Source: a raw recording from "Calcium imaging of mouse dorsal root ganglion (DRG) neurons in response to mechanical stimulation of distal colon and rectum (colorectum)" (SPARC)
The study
The authors image whole mouse DRGs, ex vivo and still connected to the colorectum, while stimulating the colorectum by distension, mucosal shear or chemicals, to characterise colorectal afferents and map where their cell bodies lie in thoracolumbar and lumbosacral ganglia.

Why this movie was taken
It is one of many routine recordings, not chosen for its content and possibly uneventful. It shows the T13 DRG of a female mouse, 18.5 weeks, zymosan group (not explained in the record). VGLUT2 sensory neurons express GCaMP6f (brighter when calcium rises); only a small share of a ganglion's neurons serve the colon. The stimulus, read from the file name, is fluid flow along the colorectal lining; onset times are not recorded. Widefield; 175 frames, 0 to 34.8 s, about 0.2 s apart, one in 12 of 2100 kept, so brief events can be missed. The record's frame rate and pixel size do not fit this file; scale unknown. Top: fluorescence as deposited, reduced. Bottom: same field, aligned, each spot's rise over baseline relative to its surroundings (black none, white 4%), lightly smoothed. It hides field-wide changes; focus shifts, movement, debris or dust on the optics can also light it up.

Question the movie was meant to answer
Do any neurons in this ganglion change their calcium signal during mucosal shear, and if so which, when and for how long?

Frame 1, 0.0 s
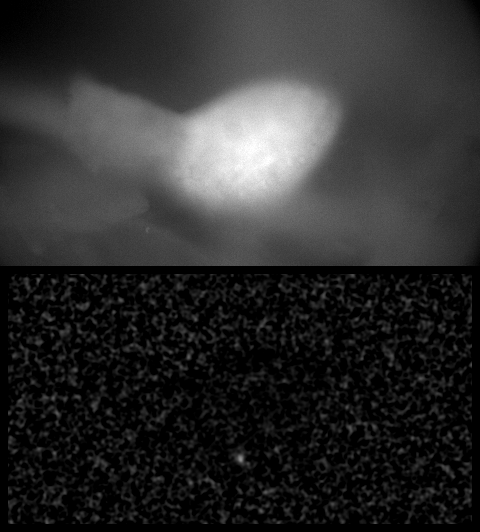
The T13 ganglion holds the cell bodies of sensory neurons whose peripheral fibres run to the body wall and viscera, and whose central fibres run to the spinal cord. A small minority of them serve the colorectum. Fluid flowing over the lining should deform the mucosa and open mechanically gated channels in sensitive endings. Spikes then travel along the nerve to the ganglion, where those that invade the soma open voltage-gated calcium channels, so GCaMP6f brightens and fades over roughly a second or more. The recording tests which cell bodies, if any, report that shear.

The ganglion is the bright oval, with its attached nerve or root as the dimmer band tapering away from one end. Resting GCaMP6f from many packed, overlapping VGLUT2 neurons gives it a nearly continuous glow in which few somata can be told apart.

Almost all of the ganglion is quiet now, with one exception: a compact spot inside the ganglion, near its lower margin, stands slightly above its own baseline. It is probably one neuron with raised calcium, either firing spontaneously or still recovering from earlier activity. With stimulus onset unknown, it cannot be credited to shear, and a single frame cannot exclude a focus shift or debris.

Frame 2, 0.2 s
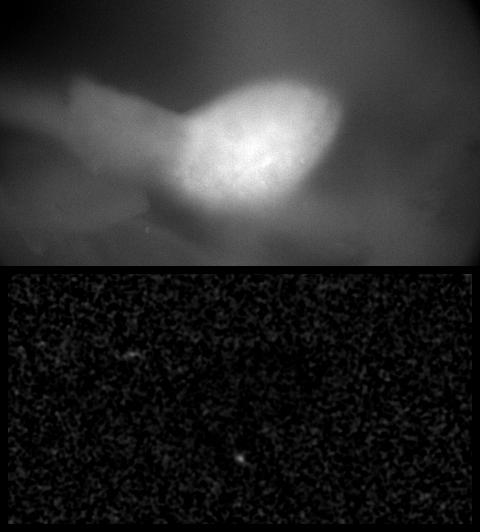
The one active-looking cell near the ganglion's lower margin still holds its raised GCaMP6f signal, at the same place and about the same strength as 0.2 s earlier. Persistence across two frames makes random noise unlikely and fits a neuron whose calcium stays up while pumps and exchangers slowly clear it, or while it keeps firing. A fixed speck or a small focus offset could also look this steady, so the signal's later decay or repetition will be the better test.

The rest of the ganglion shows no new responding cell body, so there is no sign yet of a group of afferents recruited by shear. A faint, elongated streak has appeared along the upper edge of the attached nerve or root, where axons rather than somata should predominate. Its shape and position on a tissue border suggest slight movement of that edge more than a neuronal calcium rise.

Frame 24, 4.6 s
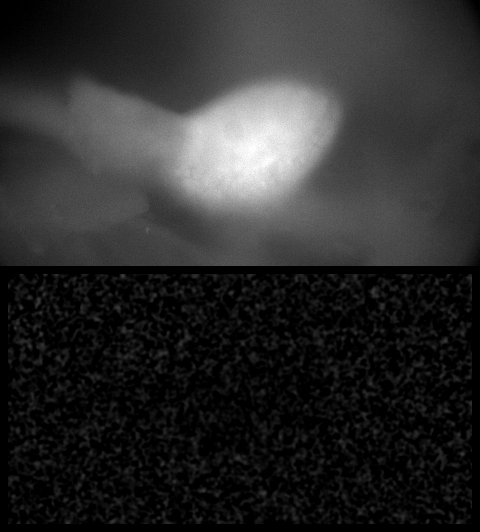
The one active-looking cell near the ganglion's lower margin has cleared much of its calcium but has not fully recovered. Its GCaMP6f signal falls from about 2.6% to 1% over the first two seconds, wavers with a small bump near 3.2 s, and at 4.6 s is a remnant of about 1%, hard to tell from noise in a single frame. The initial fall argues against a fixed speck and fits calcium clearance through membrane pumps, exchangers and uptake into stores. The lingering remnant is too long for one spike, so the cell either held a larger load from a burst or keeps firing at a low rate. The ganglion's fine texture changes by only about 1%, so focus drift can explain little of the fade.

No other cell body has clearly responded, so there is no sign of shear-recruited afferents. The faint streak on the nerve's edge comes and goes on both sides of that edge, which supports tissue movement over axonal calcium. Because the cell's signal was already raised when recording began, its trigger remains unknown.

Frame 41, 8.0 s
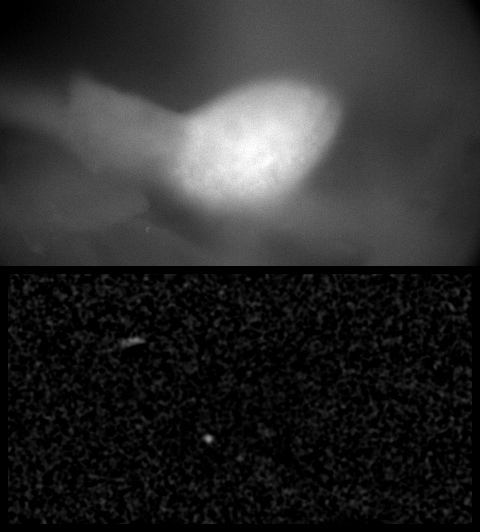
At least two cell bodies in the ganglion now seem to be active, on different time courses. The lower-margin cell, which had kept a weak remnant, builds a second, smaller rise from about 5.0 s, peaks between 6 and 7 s near 1.9%, and is declining by 8.0 s without having reached baseline. A renewed rise favours further firing over debris. A second spot, nearer the nerve, appeared weakly at 5.2 to 5.6 s, vanished, then returned by 7.0 s and has climbed to become the strongest. It is probably another neuron early in a calcium rise.

A compact spot toward the far end lasts about one second, from 6.2 to 7.2 s, and at its 6.6 s peak matches the lower-margin cell. It may be a third neuron firing briefly, though a speck flashed on the nearby ganglion border just before.

The nerve-edge streak flickers repeatedly and was strong at 5.4 and 8.0 s, so movement still competes for those moments; the second spot's steady climb between 7.0 and 8.0 s, while the streak switched sides and back, argues against it.

Shear could be recruiting a few afferents, but their staggered timing fits spontaneous firing equally well.

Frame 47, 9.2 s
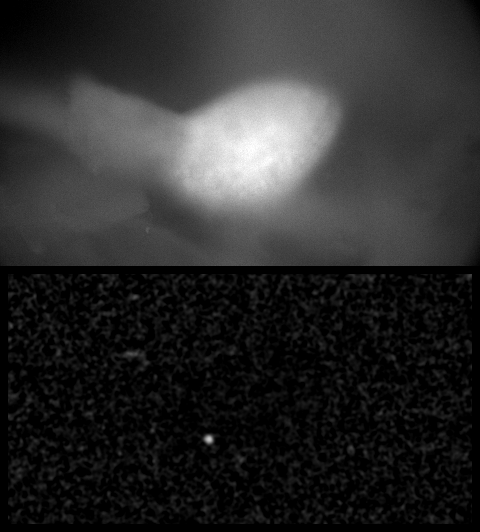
The neuron near the nerve end of the ganglion is still accumulating calcium. Its GCaMP6f signal holds from 8.0 to about 8.6 s, with a dip too small to interpret, then climbs to its strongest level so far by 9.0 to 9.2 s. A single spike should be past its peak and fading by now, so this second rise suggests that continued or renewed spiking is adding calcium faster than the soma clears it. The small percentage change probably understates the cell's own rise, because glow from neighbouring neurons dilutes it.

Movement is now a weaker explanation. The nerve-edge streak vanishes by 8.4 s and returns faintly, slightly displaced into the nerve, as if the edge had shifted the other way, while the spot stays compact and in place.

The lower-margin cell keeps a weak, steady signal of about 1%, still above its resting level, as slow clearance or low-rate firing would leave it. No other soma clearly joins in. Sustained firing in one cell could be a shear response, but ongoing spontaneous discharge remains possible.

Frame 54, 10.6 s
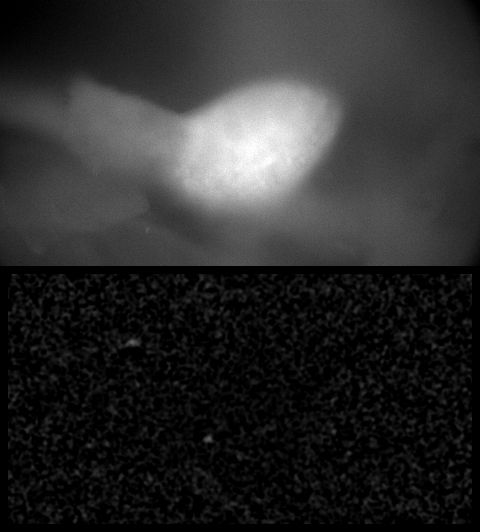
The neuron near the nerve end has probably slowed its firing sharply and spent about a second clearing calcium. Its GCaMP6f signal peaks at 9.0 to 9.2 s, declines smoothly through 9.6 and 10.0 s, and reaches about a third of its peak at 10.2 s before edging up again by 10.6 s. A smooth fall over one second fits calcium extrusion and uptake once spike-driven entry drops. The ganglion's fine texture stays visible, so defocus is an unlikely cause. The rise that began at 7.0 s has thus lasted about three seconds without a full return to rest, resembling bursts on top of low-rate firing more than one isolated burst.

The lower-margin cell keeps its weak signal near 1.3% until about 10.2 s and is dropping by 10.6 s, so its long, low calcium elevation may be ending.

The nerve-edge signal returns at 10.4 s on the outer side, with a dark band beneath it, the pairing expected of a shifting edge. The nerve-end neuron's slight recovery coincides with that shift, so two or three frames are weak evidence of new firing. Shear still cannot be separated from spontaneous activity.

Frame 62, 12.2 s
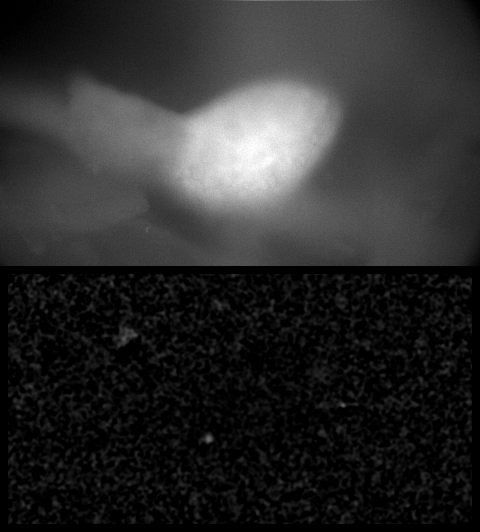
The neuron near the nerve end has fired again and is now clearing a second calcium load. Its GCaMP6f signal climbs without a break from its low at 10.2 s to a peak at 11.4 to 11.6 s, then falls to about half by 12.2 s. A rise lasting well over a second is slow for one spike, so calcium probably accumulated over several. This peak follows the last by about two and a half seconds, which suggests repeated bursts in one afferent.

Movement explains it poorly: the soma brightens steadily from 10.4 to 11.6 s while the nerve-edge signal goes from strong on the outer side, through a minimum, to strong farther into the nerve. A shift that reverses should not produce one smooth rise.

The lower-margin cell loses most of its remaining signal by about 11 s, ending the weak elevation it had held since recording began. A thin streak just beyond the ganglion's far side at 12.0 to 12.2 s is not soma-like. No other cell clearly joins, so pulsatile shear and spontaneous bursting both remain possible.

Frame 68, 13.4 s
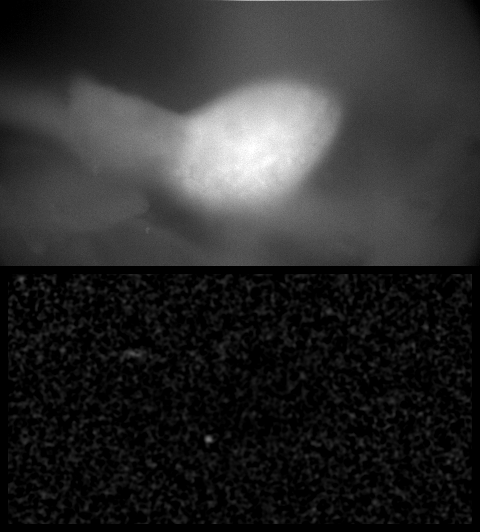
The neuron near the nerve end is probably entering a third calcium rise. Its GCaMP6f signal bottoms at 12.4 to 12.6 s, still well above rest, then recovers gradually to a compact spot by 13.4 s. Renewed spiking would add calcium before the soma has cleared the previous load, so the cell seems to fire in repeated bursts with little full recovery between them.

Movement remains a poor explanation. The nerve-edge signal is strongest on the outer side at 12.6 to 12.8 s, when the soma is already turning upward, and is farther into the nerve by 13.2 to 13.4 s, yet the soma keeps climbing through the reversal. The ganglion itself shifts far less than a cell's width, and its texture shows no change in step with this rise. Pulsatile flow could still both move the tissue and excite the ending, so the edge's movement does not rule shear in or out.

No other soma clearly joins in, and the lower-margin cell is now near rest.

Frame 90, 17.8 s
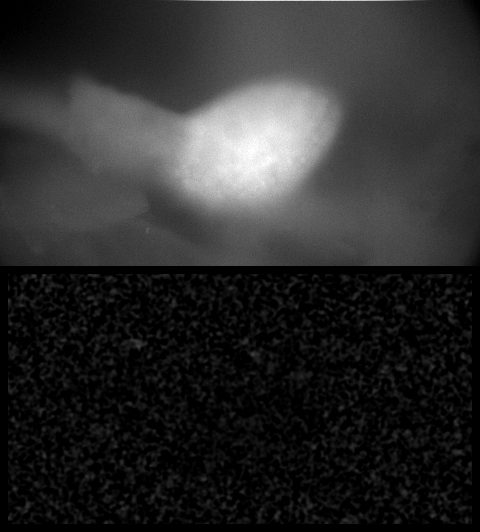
The neuron near the nerve end completes its third calcium rise as a doublet and then goes quiet. Its GCaMP6f signal peaks near 14.0 s, dips at 14.4 s, peaks again at 14.8 to 15.0 s, is below half by 15.6 s and is near background from about 16.4 s, with at most a faint bump near 17.2 s. The two humps probably mark two closely spaced bursts, after which pumps, exchangers and stores cleared the load. The first of these peaks follows the previous one by about two and a half seconds, the same spacing as before, but the second comes only about one second later and nothing strong follows, so the firing is clustered rather than strictly rhythmic.

Movement does not account for this: the nerve-edge signal is on the outer side at both peaks, and strong farther into the nerve at 16.4 s and again on the outer side at 18 s while the soma is silent.

A weak patch in the mid-ganglion rises from about 15 s to 1.5% at 16.8 s and fades within a second, and a fainter one near the upper margin comes and goes from 16.4 s. The first is above noise and may be another neuron firing briefly; the second is less certain. Burst termination could reflect shear ending, afferent adaptation or a pause in spontaneous discharge.

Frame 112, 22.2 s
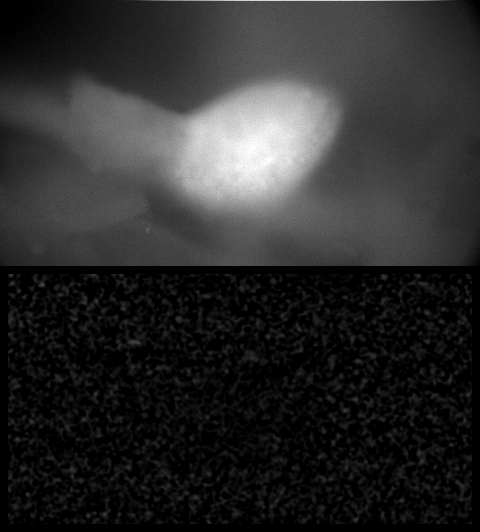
The ganglion has gone quiet, and the neuron near the nerve end has not resumed firing. Its GCaMP6f signal has been at or near background since about 16.4 s, nearly six seconds, about twice the longest gap between its earlier peaks. The bursting has therefore paused or ended, and pumps and exchangers have probably brought somatic calcium back to rest. The lower-margin cell is also silent, the upper-margin trace is gone by 18.8 s, and no other soma clearly joins in. Rises lasting a second or more should have been caught here, but single spikes or slow tonic firing could go unseen under the glow of neighbouring cells.

The nerve edge keeps shifting all the while: outward near 18 s, strongly inward at 19.6 s, outward at 21.0 s and outward again at 22.0 s, swings as large as those that accompanied the earlier activity. The soma stays dark through all of them, which is good support for the earlier rises being neuronal.

The silence fits shear ending, adaptation of the ending or a lull in spontaneous firing.

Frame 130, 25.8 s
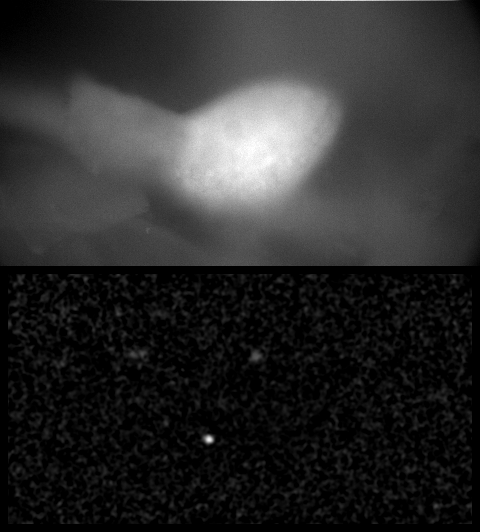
The neuron near the nerve end has abruptly raised its calcium again, ending its long quiet. The signal comes from exactly the place where this cell fired earlier, so it is almost certainly the same soma. Its GCaMP6f signal is at background at 25.2 to 25.4 s, clear at 25.6 s and already a compact, strong spot at 25.8 s, brighter than any of its earlier peaks. Such a fast rise fits a closely spaced burst of spikes opening somatic calcium channels, and contrasts with the slower build-up of its second and third episodes.

A fainter, broader patch at the upper margin first stands out at 23.8 s, flickers, then strengthens from 25.4 s in step with the neuron. This could be a second, deeper soma loading calcium, blurred because it lies out of focus, but its position close to the ganglion's edge leaves movement or refocusing possible. The nerve edge keeps shifting, inward at 22.6 s, outward at 24.0 s and inward at 24.6 s, without lighting the nerve-end cell, so movement explains its sudden rise poorly.

Renewed shear or spontaneous firing could be the trigger.

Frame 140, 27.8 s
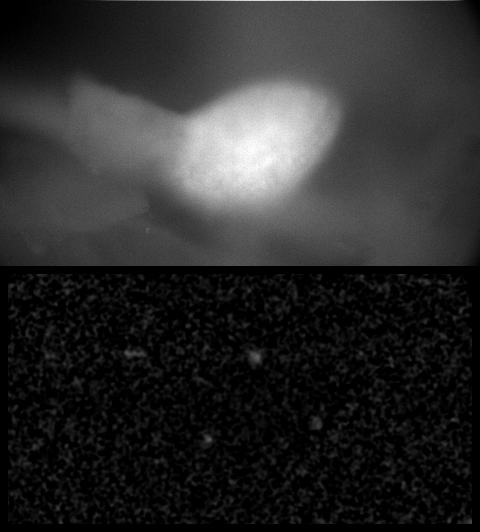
The nerve-end neuron has completed most of one large calcium transient. Its GCaMP6f signal peaks at 26.0 to 26.2 s, about 6 to 7% above baseline and its largest of the recording so far, stays high until about 26.6 s, then falls to half by just after 27 s and to less than a third by 27.8 s. A fast rise followed by a slower fall, fixed in place, is what a brief burst of spikes should produce: calcium entry stops, then pumps, exchangers and stores clear the load. The nerve edge shifts outward and back inward meanwhile without interrupting the fall, so movement explains it poorly.

The upper-margin patch peaks together with the neuron at 26.0 s, dips at 26.8 s and then holds, while a fainter patch appears toward the ganglion's far end from 26.6 s. Both could be somata, and both are broader than the nerve-end cell, as out-of-focus cells would be. They are diffuse and near the margins, however, and texture is crisper around 26 to 27 s than at 27.8 s, so focus drift remains plausible.

Staggered activity could reflect shear recruiting several afferents, but with unknown onset, spontaneous firing fits equally well.

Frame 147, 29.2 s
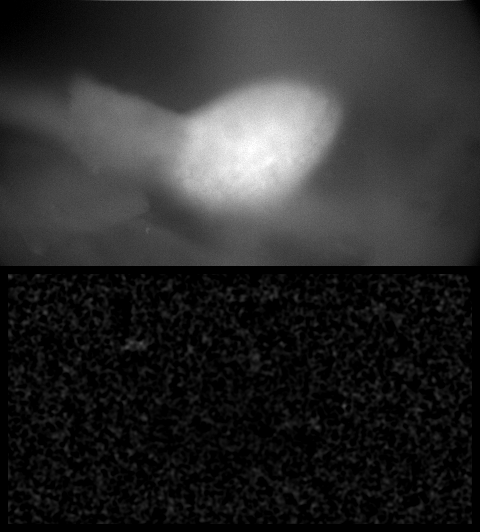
The ganglion is returning to quiet. The nerve-end neuron finishes clearing its calcium: its GCaMP6f signal fades through 28.2 s and is lost by about 28.8 s, so the whole transient lasted a little over three seconds, with no sign of a second burst.

The two marginal patches fade more slowly. The upper one declines steadily from 28.2 s and the far-end one holds until 28.8 s before dropping, and both are weak by 29.2 s. If they are somata, both have probably stopped firing and are extruding calcium. The nerve edge swings outward, inward and outward again without the patches following it, so sideways movement explains them poorly. Their overlapping decline could reflect a common input ending, such as shear stopping, or a slow focus change acting on both margins, but the differing onsets and fades also fit independent cells. They remain weaker candidates than the nerve-end neuron because their signals are dim and diffuse, even though the upper one had strengthened quickly as that neuron fired.

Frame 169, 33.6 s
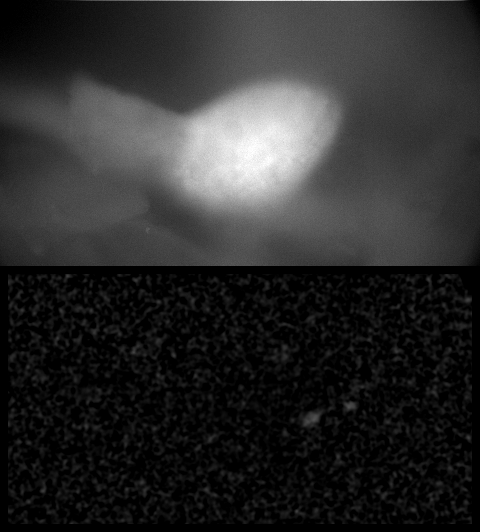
After about three seconds of quiet, activity returns. The nerve-end neuron shows a weak, brief rise from 32.2 to 33.0 s, much smaller than its earlier bursts, which fits a few spikes. A second cell, just inside the ganglion's lower margin toward the end away from the nerve, is probably starting to load calcium. Its GCaMP6f signal is absent through 32.4 s, a faint, diffuse patch at 32.8 s, and near full strength from 33.2 s. Growth over about half a second would suit several spikes adding calcium faster than the soma clears it, but only its decay can confirm a transient. The patch is broader than the nerve-end cell, as a deeper soma would look.

Another spot brightens nearby at 33.6 s, but it lies just beyond the ganglion's outline, where no somata are expected. A similar speck sat farther along that side at 32.8 s, so this may be drifting debris, which keeps the inner patch provisional.

The nerve edge moved outward and inward from 30.0 to 32.2 s without lighting the inner patch. Shear and spontaneous firing remain unresolved.

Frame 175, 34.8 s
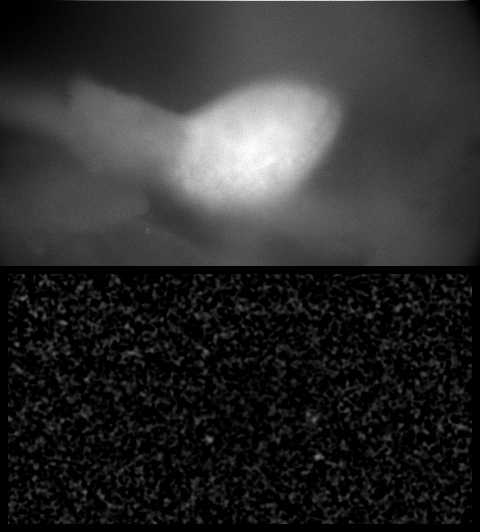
Two neurons probably hold raised calcium as the recording ends. The one inside the lower margin, away from the nerve, keeps a broad GCaMP6f signal of steady strength in one place from 33.2 s to the last frame, as sustained or repeated spiking would. The second is the nerve-end neuron: at the same spot as its earlier bursts it brightens gradually from about 33.6 s, is strongest at 34.6 s and persists at 34.8 s, so it has begun another calcium load at roughly a third of its largest peak. The last frame is noisier, and neither cell's decay is seen.

The speck outside the ganglion travels along its border while the inner spots stay fixed, so it is probably debris. The nerve edge flickers again without moving them.

Overall, a few somata produced staggered calcium rises. The best-defined one, in the nerve-end neuron, lasted about three seconds. With no known shear onset, afferent responses and spontaneous firing cannot be separated.

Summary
DRG neurons carry signals from body wall and viscera to the spinal cord. Spikes that invade a soma open calcium channels, so GCaMP6f brightens until pumps, exchangers and stores clear the calcium. Most of this T13 ganglion showed no detectable change. A lower-margin neuron began with raised calcium, lost more than half of it in two seconds, rose again to a smaller peak at 6 to 7 s, and stayed weakly raised until about 10.5 s.

A second neuron, nearer the nerve, was most active. It showed a weak rise at 5.2 to 5.6 s, raised calcium from 7.0 to about 16 s with peaks near 9.1, 11.6, 14.0 and 14.9 s, near-silence until 25.4 s, its largest transient (about 6 to 7%) peaking at 26.0 to 26.2 s, a weak rise at 32.2 to 33.0 s, and another from 33.6 s to the end. All came from the same spot, so one neuron very probably produced them.

Weaker candidates are a mid-ganglion patch (15 to 17 s), an upper-margin patch (23.8 to 29 s, strongest at 26.0 s) and the far end: compact at 6.2 to 7.2 s, diffuse at 26.6 to 29 s, and from 32.8 s. The far-end spots lie within about a cell's width of one another, so they may be one cell or neighbours. The flickering nerve edge is best read as movement, and swung just as strongly while the neurons were silent.

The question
The movie answers partly. Yes, calcium changed in one neuron very probably, and in a second probably. The neuron near the nerve was raised at 7 to 16 s, 25.6 to 28.6 s and 33.6 s to the end, besides weaker rises. The lower-margin neuron was raised from 0 to about 10.5 s, strongest at 0 s and 6 to 7 s. The patches are only candidates.

Whether shear caused any of this is not answered here. Onset is unknown and no period is known to be free of flow. Four other recordings of this ganglion, one with shear and three probably with distension, show the same nerve-end neuron bursting repeatedly, at irregular times. Its activity is therefore not specific to shear. Ongoing discharge is the simplest reading, though a muscular-mucosal afferent, the class that answers both stimuli (PMC6513768), is not excluded. Neurons with small or brief responses may have been missed.

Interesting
1. The nerve-end neuron fired in a cluster with peaks about two and a half seconds apart ending in a doublet, paused for over nine seconds, then fired again. This could mean intrinsic bursting, or repeated stimulation with adaptation and recovery. I am fairly sure of the recurrence, unsure of its cause, and lean to ongoing discharge because it bursts in every recording checked. Test: timestamped flow pulses with no-flow periods, then nerve block between colon and ganglion.

2. The lower-margin neuron was active when recording began. Mucosal afferents are generally silent at rest (PMC6288476), so this cell may be another class, may serve another organ, or may be sensitised; in other work intracolonic zymosan causes colorectal hypersensitivity (PMC3477568), but this movie has no matched control. Confidence is low. Test: compare unstimulated activity in zymosan and control T13 ganglia, with retrograde tracing from the colon.

3. The upper-margin patch strengthened within half a second of the nerve-end neuron's largest transient, about half a ganglion away, and the far-end patch followed within a second. Shared input is possible, as is coupling through satellite glia, which colonic inflammation increases in mouse DRG (PMC4602093). In another recording the upper patch rose strongly while the neuron was silent, so coincidence is at least as likely, and focus change is not excluded. Confidence is low. Test: confocal imaging with a calcium-insensitive reference dye, then gap-junction block.

